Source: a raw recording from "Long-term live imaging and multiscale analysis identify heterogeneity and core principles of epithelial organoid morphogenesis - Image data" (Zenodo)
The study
The authors seed patient-derived human cholangiocarcinoma (bile duct cancer) organoids and adult mouse pancreas organoids as cell clusters in matrix gel inside FEP-foil cuvettes. They film them for up to seven days, with temperature and CO2 control, to measure behaviour at the level of cells, single organoids and whole cultures.

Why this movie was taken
It is one of many recordings of untreated cultures, cropped by the authors in space and time from a larger recording; no treatments were compared. It shows human cholangiocarcinoma organoids. Green is LifeAct-mCherry (F-actin), magenta is H2B-eGFP (nuclei, chromatin); overlap looks white. Zeiss Lightsheet Z.1, 20x/1.0. Each frame is a maximum z-projection, so near and far walls and neighbouring objects overlap and depth is lost. 91 frames, 30 min apart (interval from the paper), 0 to 45 h from the first frame; time after seeding is unknown. Medium was exchanged about every 48 h, at unknown times. Scale about 0.34 µm per pixel (uncertain), so the field is about 160 µm wide. Fixed contrast, enlarged 3x, no drift correction.

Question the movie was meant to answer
How, if at all, do the shape, size, position and cell arrangement of the organoids change over time?

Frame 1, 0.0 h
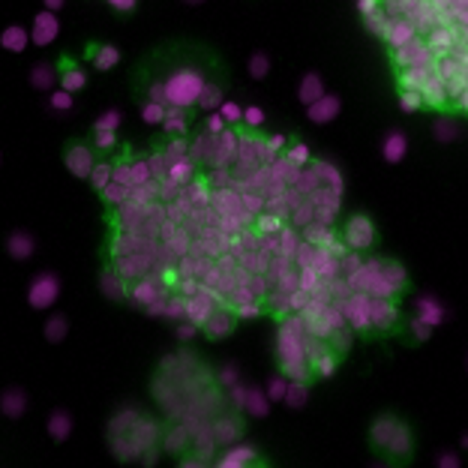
Human cholangiocarcinoma organoids grow from bile duct cancer cells that retain some epithelial behaviour: the cells adhere to one another, anchor to the surrounding gel, divide, and in similar cultures often polarise around a fluid-filled lumen. H2B-eGFP marks their chromatin, so it can reveal division, death and cell position, while LifeAct-mCherry reports the F-actin cortex that sets cell shape and tension. With no treatment applied, the recording asks whether these clusters spread, compact, fuse, hollow out or break apart on their own.

At the start, the central organoid is an irregular, multi-lobed aggregate of tightly packed nuclei rather than a smooth cyst. No lumen is evident, although the projection of near and far walls could hide one. F-actin is concentrated in stretches along its outer edge, and fine protrusions fringe one lobe, suggesting that surface cells are engaging the matrix; a few intense internal foci could be small apical pockets or dying cells. Rounded cells bulge from its margin, either joining or leaving. A denser, actin-rich organoid and dimmer clusters lie nearby, potential fusion partners. Many isolated nuclei around them show little LifeAct signal; they are probably single or dying cells left from seeding, or cells expressing little reporter.

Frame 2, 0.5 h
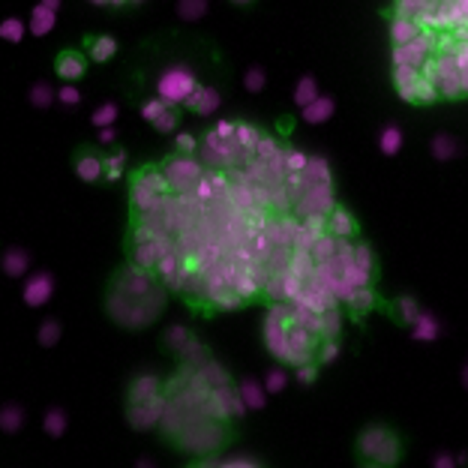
The central organoid contracts as a unit: both flanks move inward by several times more than the isolated nuclei in the gel shift, so this is tissue deformation rather than drift. The bright LifeAct focus travels inward with the left flank, and the neighbouring actin-rich organoid also withdraws its near edge. A likely driver is actomyosin tension carried between cells by their junctions; cell loss alone would hardly shrink both flanks so coherently in 30 minutes. The shared timing could reflect a common disturbance or coincidence. Nuclei inside become harder to resolve, probably because the mass thickens in depth, so volume need not have fallen.

Weakly attached cells do not follow. A cell touching the left margin now sits apart, and on the opposite side an actin-rich strand still tethers an outlying cell as the tissue retreats. A dim, rounded body at the lower-left margin is now exposed, either newly swollen or previously hidden.

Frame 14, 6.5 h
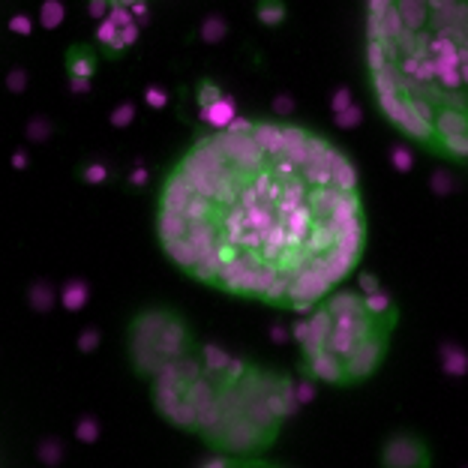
The central organoid resolves from a lobed aggregate into a smooth, compact epithelial body. Most of this happens by 1.5 h: its margin rounds, F-actin forms a nearly continuous outer contour, and pale nuclei line up as a rim around an actin-rich inner zone. Cortical tension and stronger cell-cell adhesion probably drive the rounding. Overall size then changes little, so this is rearrangement rather than growth. From 0.5 h the scattered nuclei around it shift the same way by roughly 3-13 µm, so its own displacement is largely carried by the gel.

Small, bright chromatin bodies collect at the centre, probably condensed remains of dying cells shed into a forming lumen, although projection hides whether the cavity is open. The compact LifeAct focus persists without enlarging, which weakens the idea that it is an apical pocket.

The two lower-right lobes meet different fates. The fringed outer lobe is drawn into the organoid's wall between 1.0 and 2.5 h, losing its separate outline. The rounded body beneath it is not absorbed; it stays in contact as a small organoid, with peripheral nuclei around a bright core. The neighbouring large organoid now bulges outward, smooth-walled with central chromatin clumps, reversing its earlier retreat. Below, the dim rounded body comes to abut the adjacent cluster, but fusion is not established.

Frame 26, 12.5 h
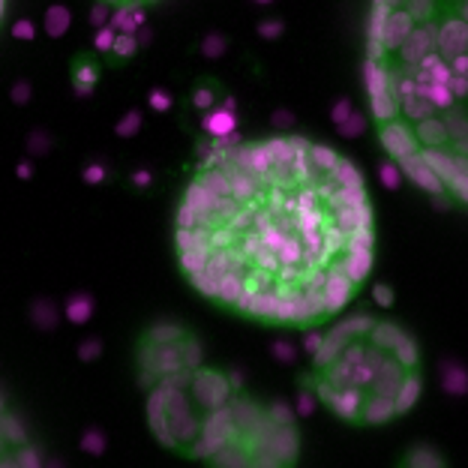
The central organoid is probably polarising from a compact mass into a wall around a core. From about 8.5 h, F-actin gathers into a ragged ring between the rim nuclei and the central chromatin bodies, and the ring is clearest by 11.5–12.5 h. This fits apical actin assembling around a debris-filled lumen, although projection could also superimpose basal cortex. The organoid rounds further without growing. As its upper-left margin withdraws, it leaves LifeAct-positive specks, probably retraction remnants. The compact LifeAct focus moves round the core instead of into it, and rim nuclei on every side shift the same way by about 12°, mostly before 10.5 h. Scattered nuclei outside do not circle with them, so the whole organoid probably turns slightly and carries the focus along.

The lower-right organoid hollows faster. From 8.5 h its nuclei form a thin rim around small chromatin bodies, and its diameter rises by roughly 15%, probably through fluid secretion. Its contact with the parent narrows, so it is separating. The large neighbour also expands, and its wall nuclei lie flattened along the margin, consistent with stretching. Below, the middle body acquires a rim and dim interior, yet the cluster boundaries persist, so fusion remains unsupported.

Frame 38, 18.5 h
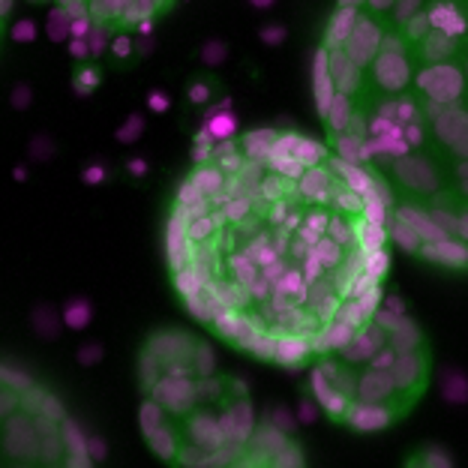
The central organoid opens its lumen and becomes a cyst, supporting the earlier reading of polarisation around a debris-filled core. Until about 15.5 h its size barely changes while the ragged LifeAct ring sharpens. From 16.5 to 18.5 h the ring sweeps outward and smooths into a taut, nearly continuous line, the wall thins toward a single row of nuclei, and the chromatin bodies spread apart inside. Overall diameter rises by roughly 15–20%, mostly in these last hours, too fast for division to explain; fluid secretion behind sealed junctions probably inflates the lumen, stretching the apical actin belt.

The lower-right organoid shrinks slightly at 13.5 h, then exceeds its former size by 15.5 h, suggesting a brief leak and refilling. The parent's expansion closes the gap between them, so the separation I inferred has not lasted. The large neighbour also swells until its wall meets or overlaps the central organoid's in projection; both outlines persist, so fusion is not shown. Isolated nuclei stay nearly in place, excluding bulk drift.

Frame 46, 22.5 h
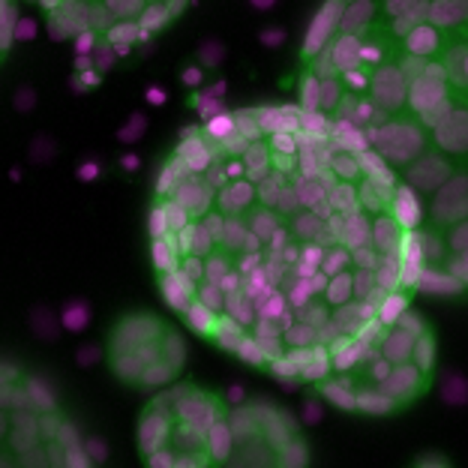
The central organoid keeps inflating as a sealed cyst, widening by about 20% in four hours at a fairly steady pace. Many rim nuclei look more stretched, and the inner LifeAct line, still indented at 18.5 h, rounds out and moves closer to the outer edge. Luminal pressure is probably unfolding the apical surface and thinning the wall; sustained fluid secretion explains this better than division. The chromatin debris stays clustered toward the lower part of the lumen, so it is probably not attached all round the wall. The growing wall reaches the bright isolated nucleus at its upper margin, which barely moves.

The large neighbour proliferates while it swells. Condensed chromatin at 18.5–19.0 h gives way at 19.5 h to two small nuclei flanking an intense LifeAct band, probably the closing cytokinetic ring. Another wall cell shows a condensed chromatin plate at 22.0 h and two separated, parallel sets at 22.5 h, a clear anaphase.

Below, the dim upper body and the hollow middle one part into two spheres, which argues against fusion. From 20 h the middle body shrinks and its LifeAct gathers around a small central cavity, consistent with lumen leakage followed by contraction. The organoids therefore inflate and deflate independently.

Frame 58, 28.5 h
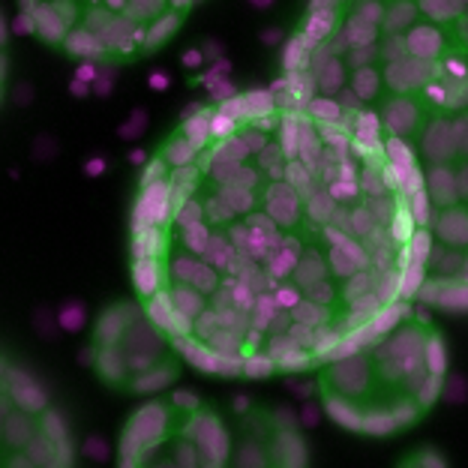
The central organoid's inflation stalls, and its wall partly recovers thickness. The cyst widens until about 25 h, then its outer diameter changes by only about 2%. From 26.5 h the inner LifeAct line instead draws inward, most obviously on the left, leaving a broader nuclear wall and a narrower lumen. Modest fluid loss with actomyosin contraction could let stretched cells become taller, although a tilted wall in projection could exaggerate this.

The epithelium also rotates. The compact LifeAct focus travels about 35° along the wall by 26.5 h, and rim nuclei on every side move the same way, by about 25° on average, while the nuclei in the nearby gel hold their places. This is probably collective migration on the matrix; rotational migration of this kind typically accompanies acinus-like structures [PMC12714399]. At 28.0–28.5 h the focus projects on the luminal side of the inner line; it may be a fragment moving inward, or an effect of the tilted wall.

In the large neighbour, two wall cells divide. One condenses at 26.0 h and is a pair of small nuclei by 27.0 h; another holds a plate at 27.5–28.0 h and two separated sets by 28.5 h. Its wall crosses the central organoid's outline intact, indicating overlap in depth rather than fusion.

Below, the previously shrunken middle body has regained a large cavity by 25.5 h, supporting leakage and refilling, while the dim upper one begins to hollow.

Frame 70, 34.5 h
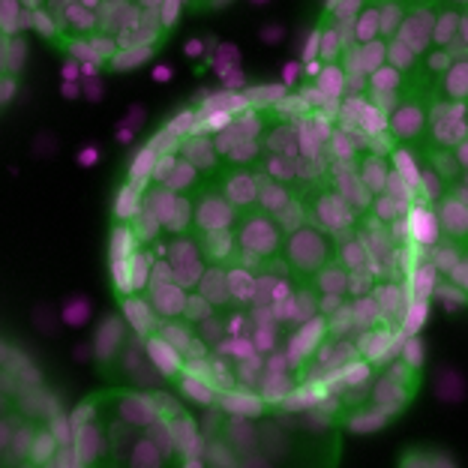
The central organoid resumes inflating, so the earlier stall was a pause. Its outer diameter rises steadily, by about 5% up to 31.5 h and roughly 10% by 34.5 h. The thick left wall thins as it goes: its inward LifeAct line breaks into folds at 30.5–31.5 h and then lies close to the outer edge. Renewed luminal pressure probably flattens this apical surface. Nuclei in the overlying walls look rounder and more widely spaced, as expected if their cells spread. The chromatin debris shifts toward the lower wall by more than the organoid's centre does, consistent with loose material in fluid.

The compact LifeAct focus rejoins the inner line by 29.5–30.0 h, so it has not been extruded. It then moves about 30° further, while rim nuclei turn the same way unevenly, by only about 10° on average; rotation has slowed or tilted, or the focus partly slides. One right-flank nucleus brightens and bulges by 34.5 h, possibly before division, but no plate is visible there. The large neighbour does divide: a plate at 33.0 h becomes two separated sets at 33.5 h.

The lower-right organoid becomes overlapped by its parent; a curved wall showing through suggests it remains separate. Below, the middle organoid's upper wall buckles inward at about 29.5–31.5 h and smooths again as it enlarges.

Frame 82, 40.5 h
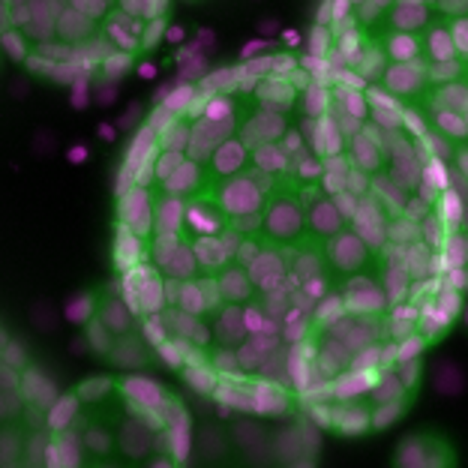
The central organoid keeps inflating while its wall cells divide. Its diameter rises steadily by nearly 10%, mostly upward and toward the large neighbour. Nearby isolated nuclei shift away while distant ones hardly move, so the cyst is probably pushing the gel. Continued fluid secretion probably drives this, with division adding cells to cover the larger surface.

The bright right-flank nucleus was indeed heading for mitosis. At 36.5 h its cell rounds up, with condensed chromatin, and dents the inner LifeAct line; by 37.0 h two bright daughter nuclei sit side by side in the wall, and the line is smooth again by 37.5–38.0 h as they move apart. Beside it in projection, a rounded cell with condensed chromatin at 36.5 h is in clear anaphase at 37.0 h, two parallel sets inside a LifeAct-outlined cortex. At 40.5 h another cell holds a metaphase plate inside a rounded, actin-rich cortex. Mitotic cells therefore round up within the stretched wall.

The LifeAct focus slides along the lower wall toward the right flank by about 14°. Rim nuclei turn the same way by about 8° on average, which fits slow rotation of the epithelium. Where the lower-right organoid overlaps it, the inner line becomes ruffled beside small chromatin bodies by 39.5–40.5 h, perhaps a dying cell. That smaller organoid's own complete wall and LifeAct ring now show through, strengthening the case against fusion.

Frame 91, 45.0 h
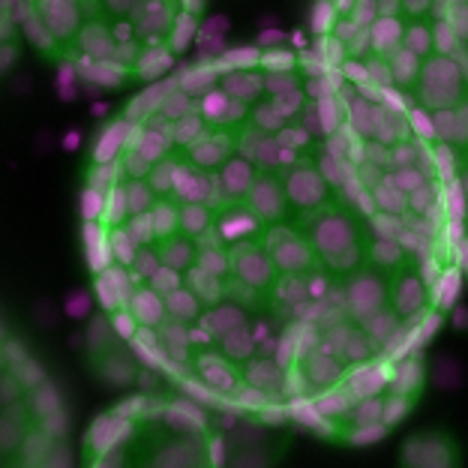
The central organoid ends the recording as an inflating, proliferating cyst. It widens by about another 5%, mostly into the free gel on its left, less along the other axis. The metaphase plate is replaced by two small nuclei by 41.0 h, probably its daughters. A second cell condenses at 41.0 h and shows two separated bodies at 41.5 h. At 43.0 h another rounded cell has condensed chromatin, and by 43.5 h its sets have separated; a second pair lies nearby. A fresh plate stands at 45.0 h. Division probably supplies cells while fluid pressure supplies most of the stretch; the thinner, face-on wall may also make mitoses easier to see.

A small LifeAct ring climbs the right flank from about 42.0 h, perhaps a rounded or extruding cell. The compact focus moves about 7° the same way, and rim nuclei turn by a similar amount on average, so slow wall rotation probably continues.

Crowding increases: the upper-left organoid swells toward the central cyst, and the left-hand one appears to displace the lower sphere. Outlines still persist, so compact aggregates have become separate cysts, without demonstrated fusion.

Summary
These cholangiocarcinoma cells retain enough epithelial organisation to turn an irregular aggregate into a cyst. From 0 to 1.5 h the central aggregate contracts and rounds, probably through cortical tension and cell-cell adhesion, while weakly attached cells are left behind. By 2.5 h its fringed lobe has been drawn into the wall, whereas a rounded body beside it stays a separate small organoid. By 6.5 h a nuclear rim surrounds bright chromatin bodies, probably remains of dead cells. A LifeAct ring gathers inside the rim from about 8.5 h, consistent with an apical actin belt around a forming lumen.

From 16.5 h the ring sweeps outward and the wall thins toward one row of nuclei, as expected if fluid secretion inflates a sealed lumen. Inflation pauses at about 25–28 h, when the left wall starts to thicken, then resumes until 45 h. Mitoses in the wall, including anaphases at 37.0 and 43.5 h and a metaphase plate at 45.0 h, show that the stretched epithelium still proliferates. Division supplies cells, while luminal pressure probably supplies most of the expansion. Neighbouring organoids hollow, swell and divide on their own schedules.

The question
The movie answers it partly. Shape and arrangement change clearly: the lobed mass at 0 h is compact at 6.5 h, and a thin-walled cyst by 22.5 h. In projection, the central organoid's mean diameter nearly doubles from 6.5 to 45.0 h, from about 65 to 125 µm if the scale holds, with little growth before 15.5 h and a pause near 26 h. Its position shifts modestly, and much of the early shift, before 6 h, is shared with the surrounding gel; neighbours crowd together, but persistent outlines at 34.5 and 45.0 h argue against fusion. Its wall also turns, most clearly at 22.5–26.5 h. Projection hides true volume, cell number and the depth of contacts. One fully framed organoid, with no perturbation, cannot establish the cause or how typical this is, although a second untreated recording also begins with an irregular body that rounds within 0.5 h and inflates into a cyst.

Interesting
Neighbouring organoids shrink and refill independently: the lower-right one at 13.5–15.5 h, and one below between 20 and 25.5 h. Another untreated recording shows a larger collapse and refilling. Transient leaks through the wall could relieve pressure. Shrinkage is visible; leakage is a moderately confident guess. In human gallbladder organoids, forskolin-driven swelling needs chloride [PMC9171199], so luminal dye to reveal escape, with CFTR or myosin inhibitors, would separate secretion from contraction.

The compact LifeAct focus moves roughly 80° around the central wall, in projection, between 22.5 and 45.0 h. Until 26.5 h wall nuclei on every side move with it while gel nuclei stay put, so the epithelium rotates collectively then; confidence is fairly high. Later the nuclei turn less, and less evenly, than the focus, so it may also slide or the axis may tilt. Tracking nuclei in the unprojected stacks would decide.

The chromatin debris, prominent at 6.5 and 22.5 h, is sparse by 45.0 h, although wall nuclei remain bright, so bleaching alone is unlikely. It may be degraded, dispersed, or engulfed by wall cells. The decline is fairly certain, the mechanism unknown. Labels for dying cells and lysosomes, with inhibition of engulfment, could test this.

